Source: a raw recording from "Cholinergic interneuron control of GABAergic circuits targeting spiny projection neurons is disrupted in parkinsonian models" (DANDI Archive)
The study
Cholinergic interneurons release acetylcholine, which acts on GABAergic interneurons that regulate spiny projection neurons. The authors compare this circuit in control and Parkinson's-model mice.

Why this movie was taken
It is one of many repeated trials imaging electrically evoked acetylcholine release in both groups; it was not chosen for what it shows. It is a 280 µm sagittal slice from a model mouse (C57BL/6 male; keywords list dopamine depletion), mouse 2, slice 2, field 4, trial 2. Any drug treatment is not stated here. Two-photon imaging of GRAB-ACh3.0, a membrane sensor that brightens on binding extracellular acetylcholine. Left: fluorescence, fixed contrast. Right: dF/F against the 3 s before the pulse, black -20%, white +150%. The field is a disc 50 µm across (0.13 µm raw pixels, enlarged 3x); corners and central dot are unscanned. 176 frames, about 0.05 s apart, 0 to 8.991 s. One electrical pulse is logged at 4.95 s, from a bipolar electrode outside the field. Three-frame temporal smoothing blurs onset timing, spatial smoothing (stronger on the right) blurs detail; fine flicker is photon noise. No motion or bleaching correction.

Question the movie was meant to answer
Does the sensor signal change around the pulse and, if so, when, where, how much and for how long?

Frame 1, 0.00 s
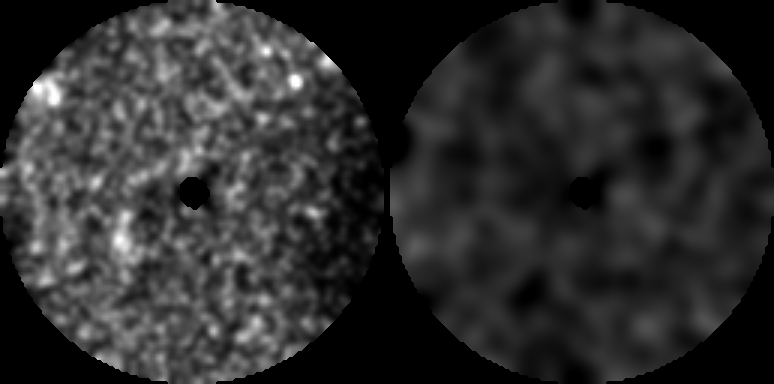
The tissue is striatal neuropil, a dense mesh of axons, dendrites and glial processes. From other work, cholinergic interneurons are a small fraction of striatal cells, but their heavily branched axons form a dense plexus, and in slices many fire on their own at a few spikes per second [PMC8878708]. The acetylcholine they release acts on nicotinic receptors on GABAergic interneurons and dopamine axons, and on muscarinic receptors on spiny projection neurons and on the cholinergic terminals themselves. Acetylcholinesterase and diffusion then clear it rapidly. Dopamine normally restrains these interneurons through D2 receptors, so its loss in a Parkinson's model could alter release.

GRAB-ACh3.0, built on a muscarinic receptor, reports acetylcholine reaching the membranes that carry it. The coming pulse should excite nearby axons and test how much transmitter they release and how long it persists.

For now the slice is unstimulated. Sensor fluorescence is grainy and spread through the neuropil, with no clear cell body; the few bright spots are probably sensor-rich membrane or autofluorescent material, and the dimmer flank may carry less sensor. Average dF/F sits about 5% above the later pre-pulse baseline, which could mean unbleached sensor or slightly more acetylcholine at the start of scanning. The patchiness in one frame cannot be told from photon noise. This shows no release event, but cannot exclude a steady acetylcholine tone already included in the baseline.

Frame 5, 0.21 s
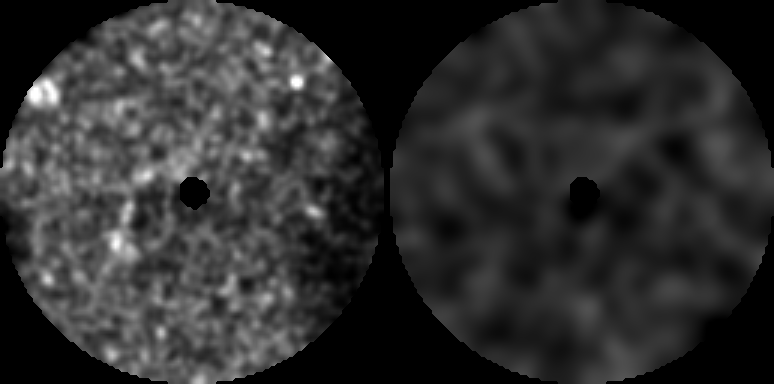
The neuropil is still at rest, with no acetylcholine release above noise over these 0.2 s. Average sensor dF/F stays about 5-6% above the later baseline, and its faint patches rearrange from frame to frame. Three-frame smoothing alone keeps a chance fluctuation visible for about 0.1-0.15 s, so patches that vanish that fast need no release to explain them. A real local release would have to outlast that window, or recur in one place, to stand out.

The brightest spots, and a thin bent strand leading from one of them toward the field centre, keep their places, so they are real structures rather than noise. The strand is probably a sensor-bearing neurite or glial process. Cholinergic interneurons may still be firing spontaneously, but release from scattered, unsynchronised axons could be too small, or too steady, to stand out here.

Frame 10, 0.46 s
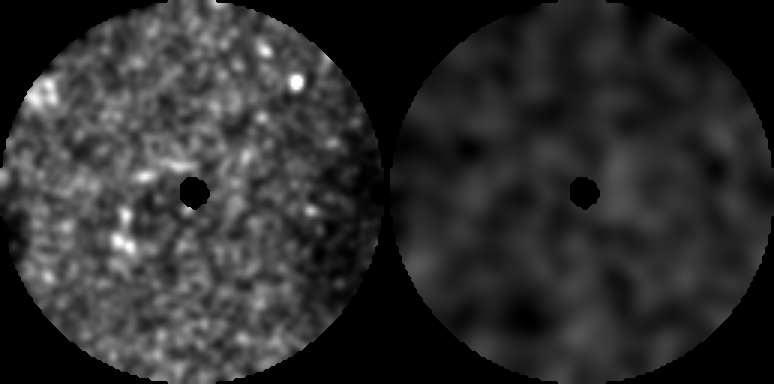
The striatal neuropil is still at rest, and no acetylcholine release stands out about 4.5 s before the pulse. The one candidate is a faint rise in sensor dF/F beside the unscanned centre, which appears at about 0.36 s, is clearest at 0.41 s and is already weaker and reshaped by 0.46 s. A small spontaneous release from one cholinergic axon could look like this. However, a dip of similar strength sat on the other side of the centre from 0.21 to about 0.31 s, and three-frame smoothing alone can stretch noise over this long, so chance is the safer reading. A rise that held its place over the next few hundred milliseconds would favour release.

The bent strand and the bright spots stay put, so the tissue is not visibly drifting. Any ongoing pacemaker firing is therefore adding no resolvable, synchronised acetylcholine rise across these 50 µm.

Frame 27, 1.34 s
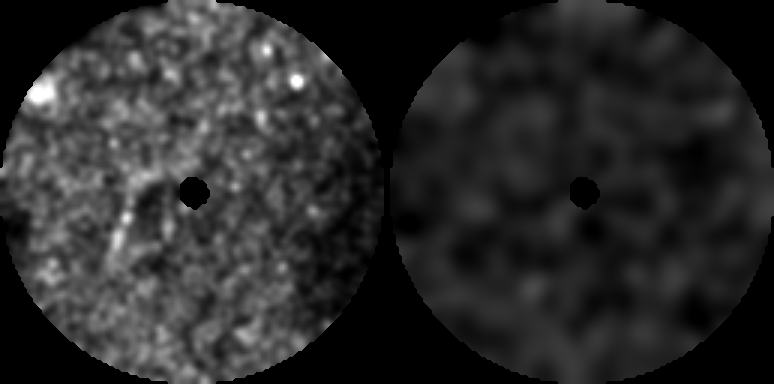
The striatal neuropil remains at rest, and the small candidate release beside the field centre has not held up. The sensor's faint rise there has lost its shape by 0.62 s. A compact patch near the same edge at 0.77 s is gone by 0.92 s, while equally weak rises and dips come and go elsewhere. Each lasts no longer than smoothed photon noise would, so noise is the better explanation. Scattered spontaneous release below it remains possible, as does a steady tone hidden in the baseline. Average dF/F meanwhile slips from about 5% to 2-3% above the later baseline, a slow, field-wide fall more like sensor bleaching than a release event.

The bent strand borders a dark oval, roughly 4 by 8 µm, beside the centre and runs on past it, about 20 µm in all. It is therefore more than the oval's edge: probably a neurite, glial process or vessel wall passing alongside. GRAB-ACh3.0 sits in membrane, so the oval is probably a sensor-poor interior such as a thick dendrite, part of a cell body or a capillary. It is much smaller than a cholinergic interneuron's soma, typically 15-25 µm across [PMC8878708], unless only its edge is in focus.

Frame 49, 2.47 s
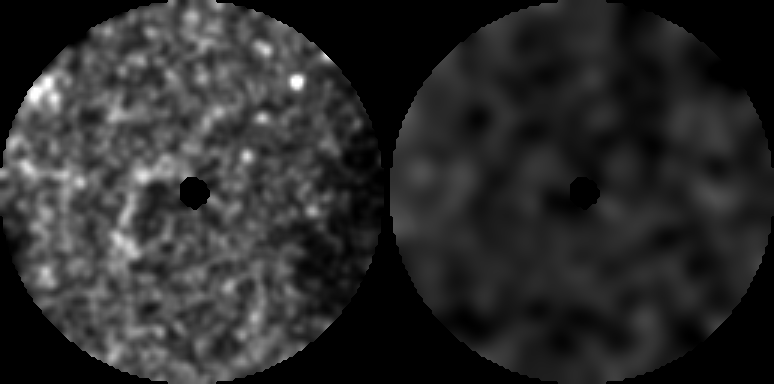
The neuropil remains at rest, with no acetylcholine release standing out over this further 1.1 s. Cholinergic interneurons in slices often fire at a few spikes per second, so any active cell with axons here probably fired several times. Release from single, unsynchronised axons is therefore either below the noise or blended into a steady level, though these cells could also be silent. The sensor's weak rises and dips still do not hold their places: the pair of patches on the flank away from the dim side at 2.11 s has changed shape by 2.26 s.

The 3 s used as baseline begin at about 1.95 s, and the field is still settling as they do: average dF/F has slipped from about 5-6% at the start of the recording to about 1-2%. A falling acetylcholine tone could do this, but recordings from control mice open with a similar decline, so bleaching of the sensor is the likelier cause. The sensor-rich strand bordering the dark oval stays in place and still continues past it, which supports a fixed structure, though its identity is unresolved.

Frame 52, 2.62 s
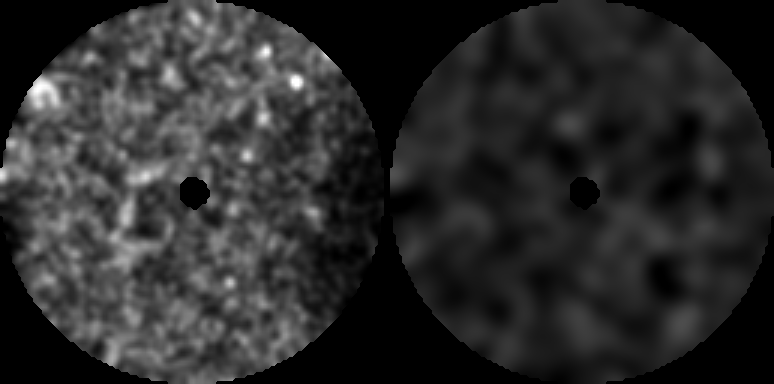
The striatal neuropil stays at rest, and no acetylcholine release stands out in these 0.15 s, about 2.3 s before the pulse. The best candidate is a weak rise in sensor dF/F beside the field centre, toward the dim flank, which appears at 2.52 s, persists at 2.57 s and has broken up by 2.62 s. One cholinergic axon releasing briefly could start such a rise, but three-frame smoothing gives a chance fluctuation the same lifetime.

A dip of similar strength forms nearby, in the sensor-poor flank, at 2.57 s and is still there at 2.62 s. Release cannot darken this sensor, and a local fall in tone would probably show more slowly, so the dip is a useful gauge of how large and lasting chance fluctuations are here. Any spontaneous cholinergic activity therefore remains unresolved.

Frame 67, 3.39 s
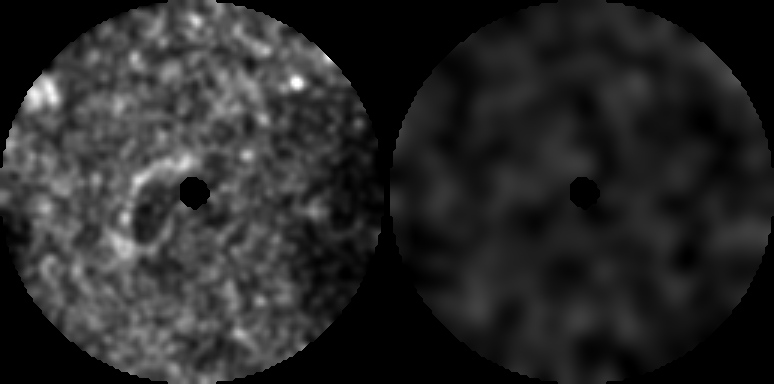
The striatal neuropil is still at rest, and no acetylcholine release stands out over these 0.8 s, with the pulse about 1.6 s away. The strongest brief rise in sensor dF/F, a compact patch between the field centre and the dim flank at 2.77 s, has not held its place by 2.88 s, which is the lifetime smoothing gives to noise. The earlier dip in the sensor-poor flank is also gone by 2.77 s and another forms elsewhere in that flank at 3.13 s, supporting photon noise as the cause.

The membrane around the dark oval now shows as a curved rim along much of its border. It has no matching dF/F rise, so the clearer outline probably reflects favourable noise rather than acetylcholine binding or a change in the cell. The side away from the centre is where the sensor-rich strand runs; the side facing the centre is only faintly outlined. A sensor-poor interior with sensor-bearing membrane beside it remains the best reading, and a small soma, thick dendrite or capillary all still fit.

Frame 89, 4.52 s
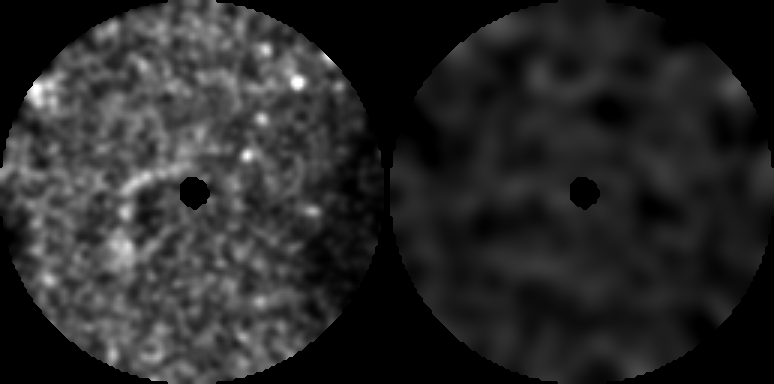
The striatal neuropil is still at rest, with no acetylcholine release standing out over these 1.1 s and the pulse about 0.4 s away. The strongest dip in sensor dF/F, beside the field centre at 3.60 s, is gone by 3.75 s. A weak band of rise between the centre and the dim flank at 4.16 s has broken up by 4.32 s, no longer than smoothed noise lasts. Average dF/F has slipped from about 1% above to about 1% below zero during the baseline period, the tail of the slow fall that began with the recording. It looks like bleaching nearing its end rather than changing acetylcholine tone, and it is far too slow to imitate a fast, field-wide rise after the pulse.

The sensor-bearing strand persists on the side of the dark oval away from the centre, and the nearly closed rim of 3.39 s does not recur. At 3.60 and 4.16 s the strand again runs on past the oval, as expected of a process passing alongside it.

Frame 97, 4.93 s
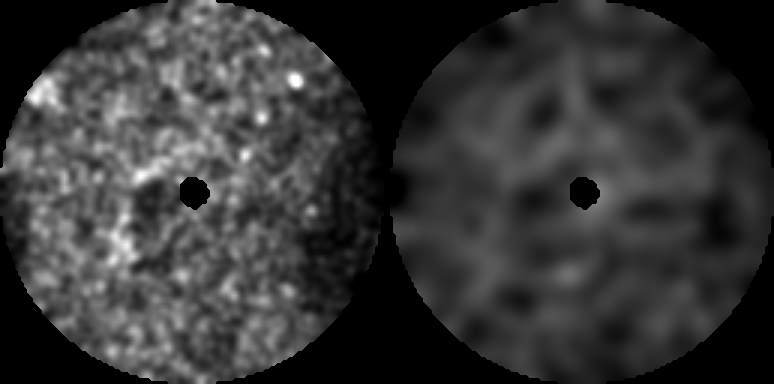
The first sign of evoked acetylcholine release now appears across the neuropil. Sensor dF/F averages about -1% through 4.83 s and only 1% at 4.88 s, then jumps to about 15% at 4.93 s, some twenty times the usual frame-to-frame change. The rise appears just ahead of the 4.95 s pulse because temporal smoothing mixes in later frames, so it should not be read as spontaneous release.

The pulse probably fires many cholinergic axons directly, and calcium entering their varicosities triggers synchronous vesicle release. That would explain a rise almost everywhere at once rather than a spreading wave, although smoothing hides the true order. The rise is already near 28% around the centre but only about 10% toward the margins. The same lead of centre over margin occurs in fields from another slice and from control mice, so it most likely reflects the order in which the field is scanned, not acetylcholine spreading outward.

The dark oval's interior brightens less than its surroundings, fitting a sensor-poor space. It still has no firm identity.

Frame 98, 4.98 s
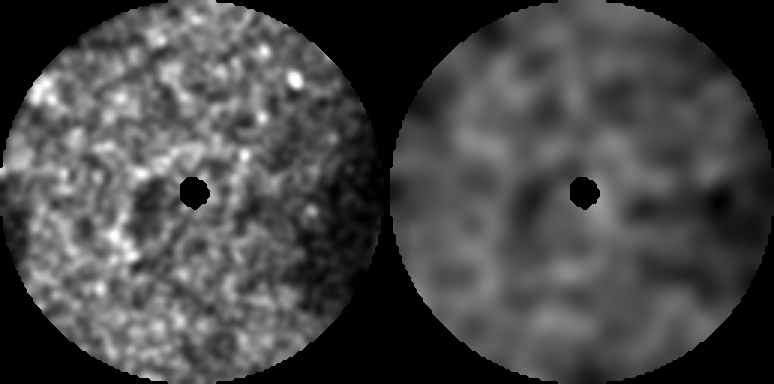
Evoked acetylcholine is still building up on the sensor: average dF/F more than doubles in 0.05 s, from about 15% to about 35%, with patches near 70%. A single pulse probably releases vesicles from many cholinergic varicosities within milliseconds. The slower climb therefore need not mean continuing release; diffusion, sensor binding and three-frame smoothing could all stretch it.

The margins are catching up with the centre, as expected if the early difference came from scan order, so many release sites recruited at once remains the simplest account. A patch beside the centre and another roughly 10 µm away were raised at 4.93 s and remain so, but smoothing alone can carry a fluctuation from one frame to the next, and single release sites cannot be resolved.

The response is weaker in the sensor-poor flank. Less acetylcholine may reach it, non-responding background may dilute it, and dF/F of dim tissue is deliberately damped here, so the size of the difference is uncertain. Part of the dark oval stays near baseline as a narrow strip beside its rim, strengthening the case for an interior with little exposed sensor.

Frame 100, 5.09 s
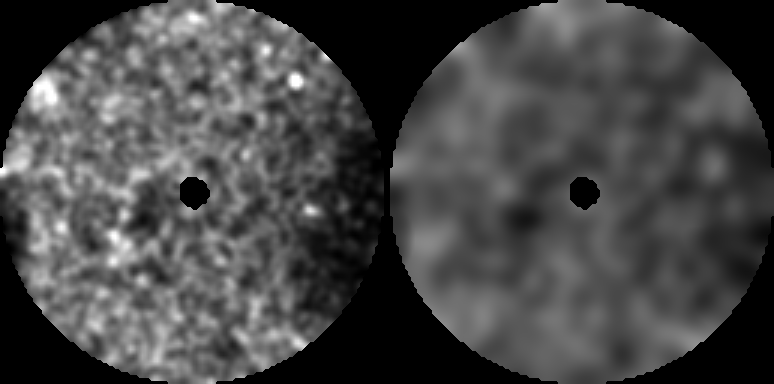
Evoked acetylcholine signal has peaked and begun to fall: average sensor dF/F reaches about 41% at 5.03 s and is down to about 34% by 5.09 s, a drop many times larger than the usual frame-to-frame change. This fits one brief, synchronous release rather than continuing output. Acetylcholinesterase and diffusion have probably begun clearing the free transmitter, while acetylcholine still bound to the sensor keeps the tissue bright, so sensor dF/F should outlast the acetylcholine itself. The fall starts nearer the centre than at the margins, matching the order in which they rose, so it again probably reflects scan order rather than faster clearance there.

The response is becoming more even, and the raised patch beside the field centre has merged into its surroundings by 5.09 s, so it gives no sign of a lasting release site. The two brightest spots rise only about 15-25%, so much of their light is probably autofluorescence or sensor that released acetylcholine does not reach. The dark oval's interior still responds least, now mainly at one end.

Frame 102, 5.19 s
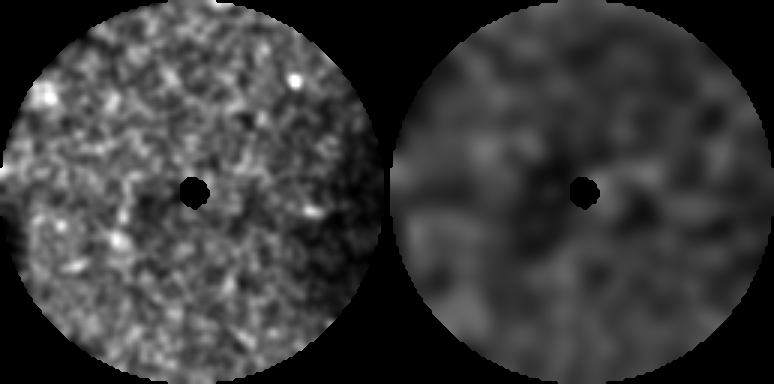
Decay is now rapid: acetylcholine is being cleared faster than it is supplied, and average sensor dF/F falls from about 34% at 5.09 s to about 19% by 5.19 s, just under half its peak some 0.15 s after that peak. Acetylcholinesterase and diffusion probably share the work; in other striatal slices, inhibiting the enzyme prolongs this sensor's single-pulse signal without raising its peak [PMC13449880]. With no second rise, one brief release remains the simplest account; any continued release must be too weak to offset clearance.

The loss is spread across the neuropil, with no clear retreating front, as expected if clearance is distributed throughout. The tissue between the dark oval and the centre nears baseline first, perhaps because sensor-poor space responds little, and partly because the centre is probably sampled at a later moment than the margins. Two small patches nearby stay raised from 5.14 to 5.19 s, but smoothing could carry noise that long.

The speed of the fall shows that the sensor itself can dim this fast in this tissue, so a brief spontaneous release could also have disappeared within a few tenths of a second.

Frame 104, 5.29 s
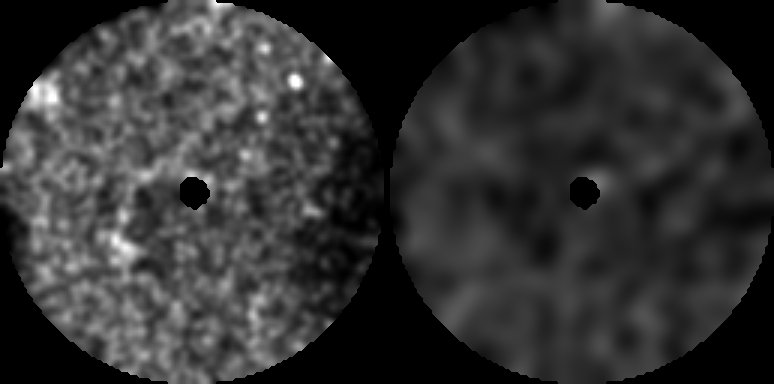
The neuropil is still clearing the evoked acetylcholine and is approaching rest: average sensor dF/F falls from about 19% at 5.19 s to about 10% by 5.29 s. It has approximately halved again in 0.1 s, as expected if acetylcholinesterase and diffusion remove a single burst without much further release. Sensor unbinding also shapes this decay, so free acetylcholine has probably fallen even sooner, and nicotinic receptors on GABAergic interneurons would have seen only a brief pulse.

The decline remains field-wide. Of the two small patches that stayed raised at 5.19 s, one has largely faded by 5.24 s and the other by 5.29 s, so neither marks prolonged release. A small rise at the rim of the unscanned centre persists, but may be noise at the scan edge.

The weakly responding zone between the oval and centre stands out less as its surroundings dim, supporting a sensor-poor space rather than faster local clearance.

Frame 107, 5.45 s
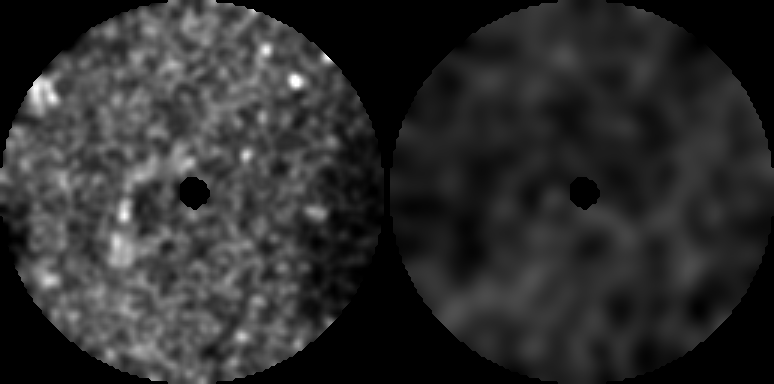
The evoked acetylcholine signal is fading into a small tail about 0.5 s after the pulse. Average sensor dF/F slips from about 10% at 5.29 s to about 5% by 5.45 s, and patchy rises and dips like those before the pulse now dominate the picture. The fall is slower than the earlier halving every 0.1 s, as expected when clearance and sensor unbinding approach completion. Averaged over the field, the remnant is still about 6% above the level just before the pulse, well beyond the frame-to-frame variation, so clearance is not quite complete.

The rise at the rim of the unscanned centre has faded by 5.34 s, so it was probably noise rather than a site still releasing.

In other work, cholinergic interneurons can pause after a burst [PMC12187130], spikes in one inhibit its neighbours through nicotinic and GABA receptors [PMC7547109], and muscarinic autoreceptors curb their release. If these cells supplied a measurable tone, such a pause could pull the sensor below baseline. No field-wide undershoot is visible yet; the darker patches beyond the oval are too brief to count as one.

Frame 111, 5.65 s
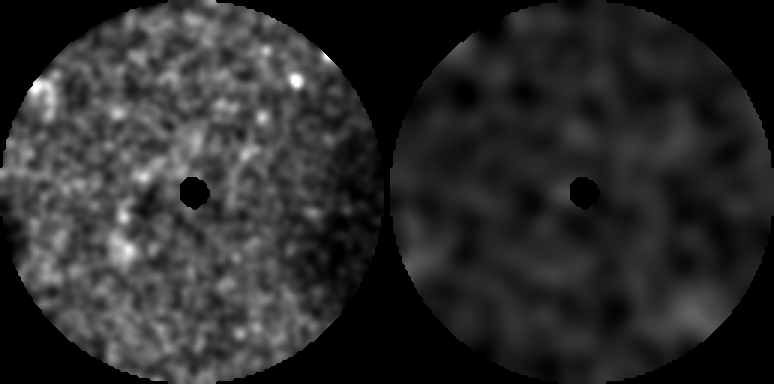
The striatal neuropil is almost back at rest about 0.7 s after the pulse. Average sensor dF/F drifts from about 5% at 5.45 s to about 2.5% at 5.65 s, still some 3-4% above the level just before the pulse, so a last trace of acetylcholine, or of acetylcholine-bound sensor, is probably clearing. There is no second rise. Any late release, whether from rebound firing of cholinergic interneurons or from recurrent circuit activity, is therefore too weak or scattered to see, except perhaps as part of this tail.

No field-wide undershoot appears either. The interneurons could still be pausing, because the fading tail, a low tone, or a tone the sensor barely detects would hide it.

A band of weak rise bordering the dim flank at 5.50-5.55 s has broken up by 5.60 s. A broader patch near the margin of that flank emerges at 5.60 s and reaches roughly 30% by 5.65 s; spontaneous local release is possible, but noise is likelier unless it persists.

The strand still continues past the dark oval at 5.55-5.60 s, favouring a process running alongside it over a closed rim.

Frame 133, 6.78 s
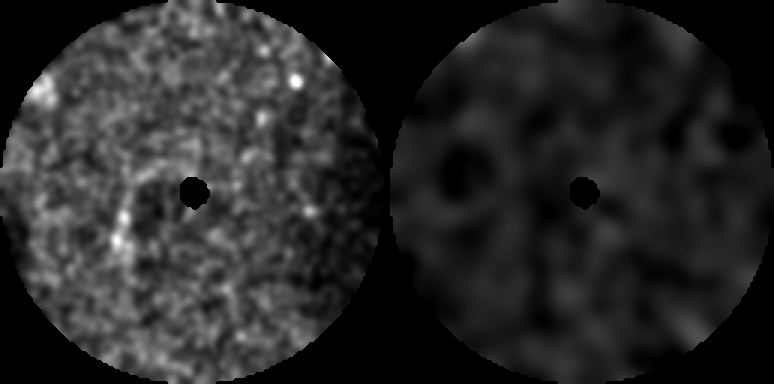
The striatal neuropil returns to rest and stays there, with no second acetylcholine release visible from 0.7 to 1.8 s after the pulse. The last of the evoked signal is gone by about 5.8 s, when average sensor dF/F regains the level it had just before the pulse, so clearance of the burst looks complete and rebound firing of cholinergic interneurons, if any, adds no resolvable synchronised signal. From then on the average holds near -1%, as before the pulse, so there is no field-wide undershoot and no sign of a paused tone. The round dip on the flank away from the dim side at 6.78 s is too local and recent to suggest a pause.

The patch near the dim flank's margin is gone by 5.86 s, as expected of noise. A similar one appears there at 6.42 s and fades by 6.58 s; a repeatedly active release site is conceivable, but each lasts only as long as smoothed noise does.

At 6.01 s, and more faintly at 6.22 s, the strand runs well beyond the dark oval, where it has been throughout: a long neurite, glial process or vessel wall passing alongside is likeliest.

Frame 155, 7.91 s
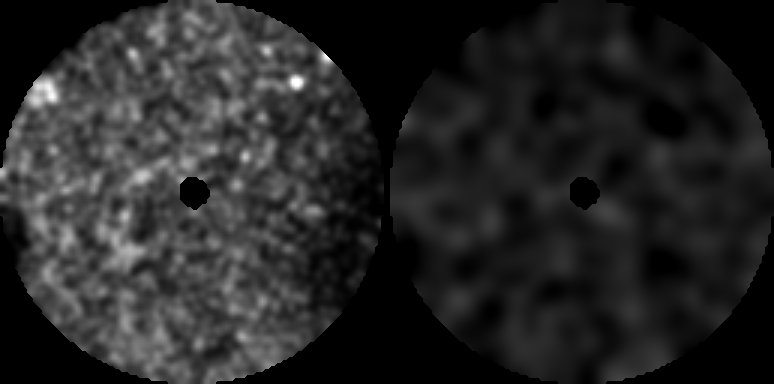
The striatal neuropil stays at rest from about 1.8 to 3.0 s after the pulse, with no renewed acetylcholine release visible. Average sensor dF/F edges down from about -1% to about -2 or -3%. A cholinergic pause would probably have produced a dip that recovered, whereas this slow, unrecovered slide looks like continued bleaching, and recordings from control mice drift down late in the same way. It is therefore poor evidence for reduced tone.

The round dip of 6.78 s is gone by 6.99 s, so it was not a lasting local loss of tone. A weak rise at the margin of the flank away from the dim side at 7.14 s is gone by 7.35 s, and a dip over the dark oval at 7.55 s has largely filled by 7.71 s. Spontaneous release could be as brief as that rise, but equally strong dips make noise likelier.

The strand curves around the oval at 7.35 s and runs obliquely past the centre at 7.55 and 7.91 s. A process that both borders the oval and continues beyond it fits both views.

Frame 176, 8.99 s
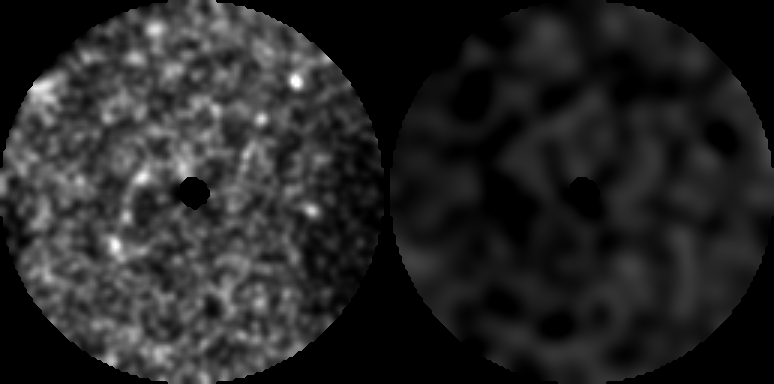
The striatal neuropil ends the recording at rest, with no renewed acetylcholine release visible from 3.0 to 4.0 s after the pulse. Average sensor dF/F sits near -2 to -3% without recovering, which suits slow bleaching better than a cholinergic pause. A weak rise between the centre and dim flank at 8.27 s has changed shape by 8.43 s and is gone by 8.63 s, so it is probably noise. The stronger mottling at 8.99 s probably reflects less temporal averaging at the recording's end.

The strand beside the dark oval has not moved or changed through the recording, and it runs on past the oval, but whether it is a neurite, glial process or vessel wall stays open.

Overall, one pulse evoked one field-wide release: sensor dF/F averaged about 41% within 0.1 s, just under half that by 5.19 s, about 5% at 5.45 s, and was back at its pre-pulse level by about 5.8 s. Brief synchronous release followed by rapid clearance explains this best, but one trial cannot show whether the Parkinson's model altered either.

